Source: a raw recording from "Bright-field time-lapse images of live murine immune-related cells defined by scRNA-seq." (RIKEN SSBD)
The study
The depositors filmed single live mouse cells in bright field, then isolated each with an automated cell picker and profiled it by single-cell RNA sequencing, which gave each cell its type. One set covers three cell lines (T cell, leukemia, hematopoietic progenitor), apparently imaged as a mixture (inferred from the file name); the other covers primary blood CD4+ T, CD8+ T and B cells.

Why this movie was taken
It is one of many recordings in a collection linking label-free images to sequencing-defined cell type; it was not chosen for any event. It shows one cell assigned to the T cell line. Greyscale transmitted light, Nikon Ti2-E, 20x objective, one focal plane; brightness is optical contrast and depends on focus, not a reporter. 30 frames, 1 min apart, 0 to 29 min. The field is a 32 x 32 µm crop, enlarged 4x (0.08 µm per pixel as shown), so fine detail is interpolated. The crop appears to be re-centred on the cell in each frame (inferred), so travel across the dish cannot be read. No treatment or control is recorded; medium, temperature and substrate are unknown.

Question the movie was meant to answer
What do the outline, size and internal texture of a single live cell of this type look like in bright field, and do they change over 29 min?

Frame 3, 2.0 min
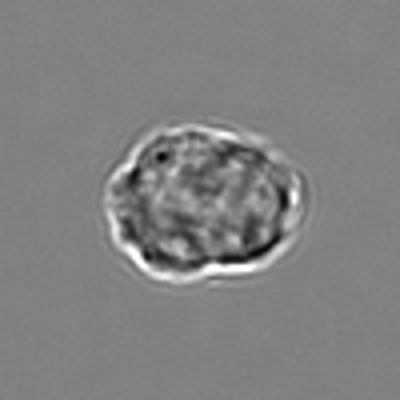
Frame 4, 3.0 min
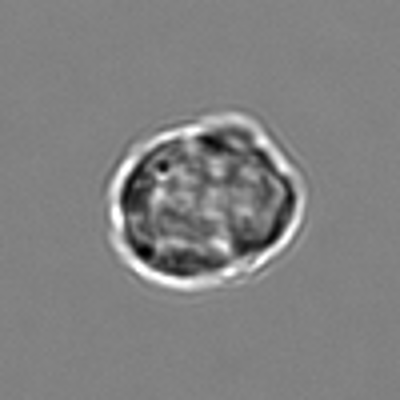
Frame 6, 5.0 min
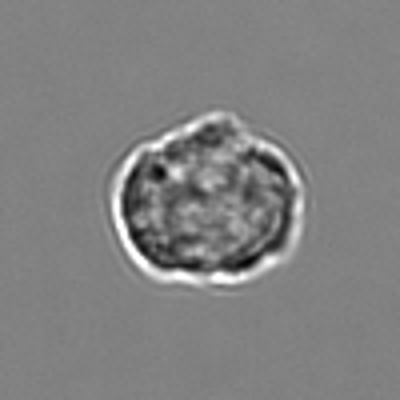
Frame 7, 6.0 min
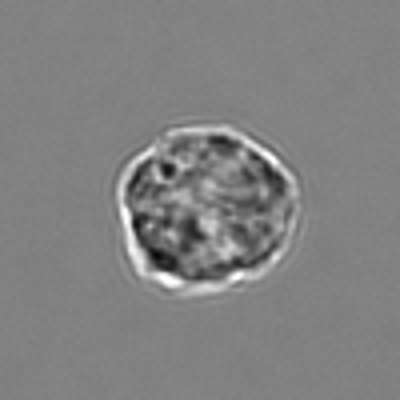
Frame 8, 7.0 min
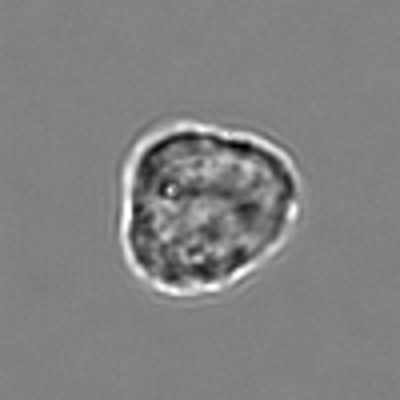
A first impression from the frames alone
Granule defocus ring varies with its distance from the cell centre, as expected for an inclusion carried over the cell's face by rolling. Seen: the granule is compact and dark at 2-6 min, about 4-5 µm from the projected centre. It has a bright centre with a small ring at 7-8 min (about 2.5-3 µm out) and a wider ring at 9 min (under 2 µm). It is a compact bright spot again at 10 min, when further out. It has its broadest ring at 12 min, within about 0.5 µm of the centre, and is then found on the other side at 13 min. Distances are my estimates from the contact sheets. Inference: an inclusion just under the surface lies furthest above or below an equatorial focal plane when it projects onto the centre, so ring width should grow as radial distance falls. The crossing is hard to achieve through a large nucleus, so the granule probably passed over or under it. The notes left rolling and organelle transport equal; this pattern favours rolling, or cortex-coupled flow around the nucleus. The path is uneven (still at 2-6 min, a sideways detour at 10-11 min), so any rolling is jerky and might be driven by the protrusions.

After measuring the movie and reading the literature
A granule's blur ring hints at its depth
In two of five live mouse immune cell movies checked, a tiny granule's blur ring tended to be wider near the cell's middle, which is ordinary optics for something changing height and does not show that the cell is rolling.

What cannot be tested comes first. There is no focus series, nuclear marker or neighbouring cell, so neither the granule's height nor rolling of the cell can be measured. A texture test for rotation was run and decided nothing.

A rounded mouse T-line cell carries a small granule that appears to move from near its upper left margin, across the middle, to the lower half in about 11 minutes. At 2-6 min it is a compact dark dot 4.4-5.0 um from the centre. From 7 to 13 min it is bright with a dark ring of 0.72 to 1.00 um. Wider rings go with positions nearer the centre (rho about -0.9, seven frames), but also with later time.

Could processing have made this? The movie was enlarged fourfold and the ring change is below one native pixel. Re-measured on the native grid, the relation falls to rho -0.66 (p 0.054), the 10-min ring is the widest, and nothing remains within 9-13 min. So the fine ups and downs in the first report are not secure. The narrow rings at 7-8 min against wider later ones are: an unchanging ring implanted at the same distances never gave so large a range in 4000 draws. Re-centring of the crop does not matter, as distances are taken from the cell outline.

Of five other movies opened, one T-line cell repeats the relation (rho -0.67, 14 frames, no time trend). That cell is nearly round without large lobes, so large protrusions are not needed. The other four had no granule I could track. The count is two of six.

The simplest reading is a transparent inclusion changing height. Such objects reverse from dark to bright through focus (PMC3928359, opened), and ring size is an established depth measure (PMC4557086). A focus step is unlikely: the rim keeps its sign, and a broad ring and a compact spot share one frame.

The shell model with focus at the equator is not supported. A granule on one hemisphere should not reverse between 4.4 and 3.1 um from the centre; focus would have to lie about 5 um off the equator (inference). A second granule, bright at 3.6-4.5 um, strains that too. An identity swap at 6-7 min would remove the difficulty.

Rolling is not favoured over flow around the nucleus: both predict this blur. Texture match against granule step gave rho -0.33 (n = 11, not significant), with unrelated frames matching almost as well, though the method recovers a near-static cell (0.96).

The finding is an ordinary, weakly measured depth cue; the record has no paper to compare.

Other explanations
These overlap, so the figures need not sum to 100%.
1. Rigid rolling, near-surface shell, equatorial focus (first reader's form): about 10% as stated. For: path across the face; implied steps 1-23 degrees; g1-g2 angle 55, 46, 47 degrees if on one hemisphere, weak. Against: contrast reversal; second granule's sign. It fails only if the dark and bright granules are the same one.
2. Organelle transport or cortical flow around a fixed nucleus: about 40%. Predicts the same rings. Weakly against: texture matches best when the granule is still (NCC 0.55 and 0.59 at steps 0.17 and 0.59 um), but over 11 steps rho -0.33, p 0.33, and unrelated pairs reach 0.54.
3. Stage focus change: about 7%. Against: rim sign constant; two blur states in one frame.
4. Identity swap between dark granule (6 min) and bright one (7 min): about 25%.
5. Cell lensing or rim overlap as main cause: about 10%. Fixed-ring implants show no trend with r, and points are at least 4.2 um from the edge in frames 8-14. Implants do not model lensing.
6. Change over time in the granule itself: about 15% in the main cell, where time correlates as well as r; plate2_62 shows no time trend.
7. Enlargement (interpolation) and estimator error: it accounts for part of the fine structure at 9-13 min, but not the 7-8 min versus later difference.

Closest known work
Nearest: PMC3928359 (opened), measured bright-field response to phase objects; central lobe changes sign through focus, with fringes. Same: reversal and rings of a small transparent object. Differs: calibrated beads, NA 1.3, no granule moving in a rounded cell. Left as new: only an uncalibrated instance in two T-line cells.

PMC4557086 (opened by passages): ring radius calibrated against off-focus distance for 3D tracking. Same principle; fluorescent beads in microfluidic flow over more than 100 um.

PMC4630642 (abstract only): 3D tracking in living cells from out-of-focus diffraction patterns; fluorescent emitters.

PMC12521481 (abstract only): holo-tomographic flow cytometry of suspended leukaemia blasts; flow and holography, not spontaneous motion in a dish.

No retrieved title or abstract described this in unstimulated T-line cells in bright field.

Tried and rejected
Unselected blobs: bright rho +0.04 (n = 95); dark rho -0.42 (n = 69) not pursued because texture and dark rim contaminate it.

Dark phase (frames 3-7): ring measure against r rho -0.70, n = 5, not significant, and the ring is poorly defined.

Central-patch matching for rotation: near-static leukemia cell median NCC 0.96, main cell 0.40, two other T cells 0.43 and 0.38, near unrelated-frame values. Neither supports nor excludes rotation.

Two-granule rigid rotation: three frames, unknown heights, too weak.

Extending the track to 14-15 min: probably the second granule (r 4.70, 3.94), left out; adding it gives rho -0.80.

Native-grid re-measurement: weakened the claim, kept in the verdict.

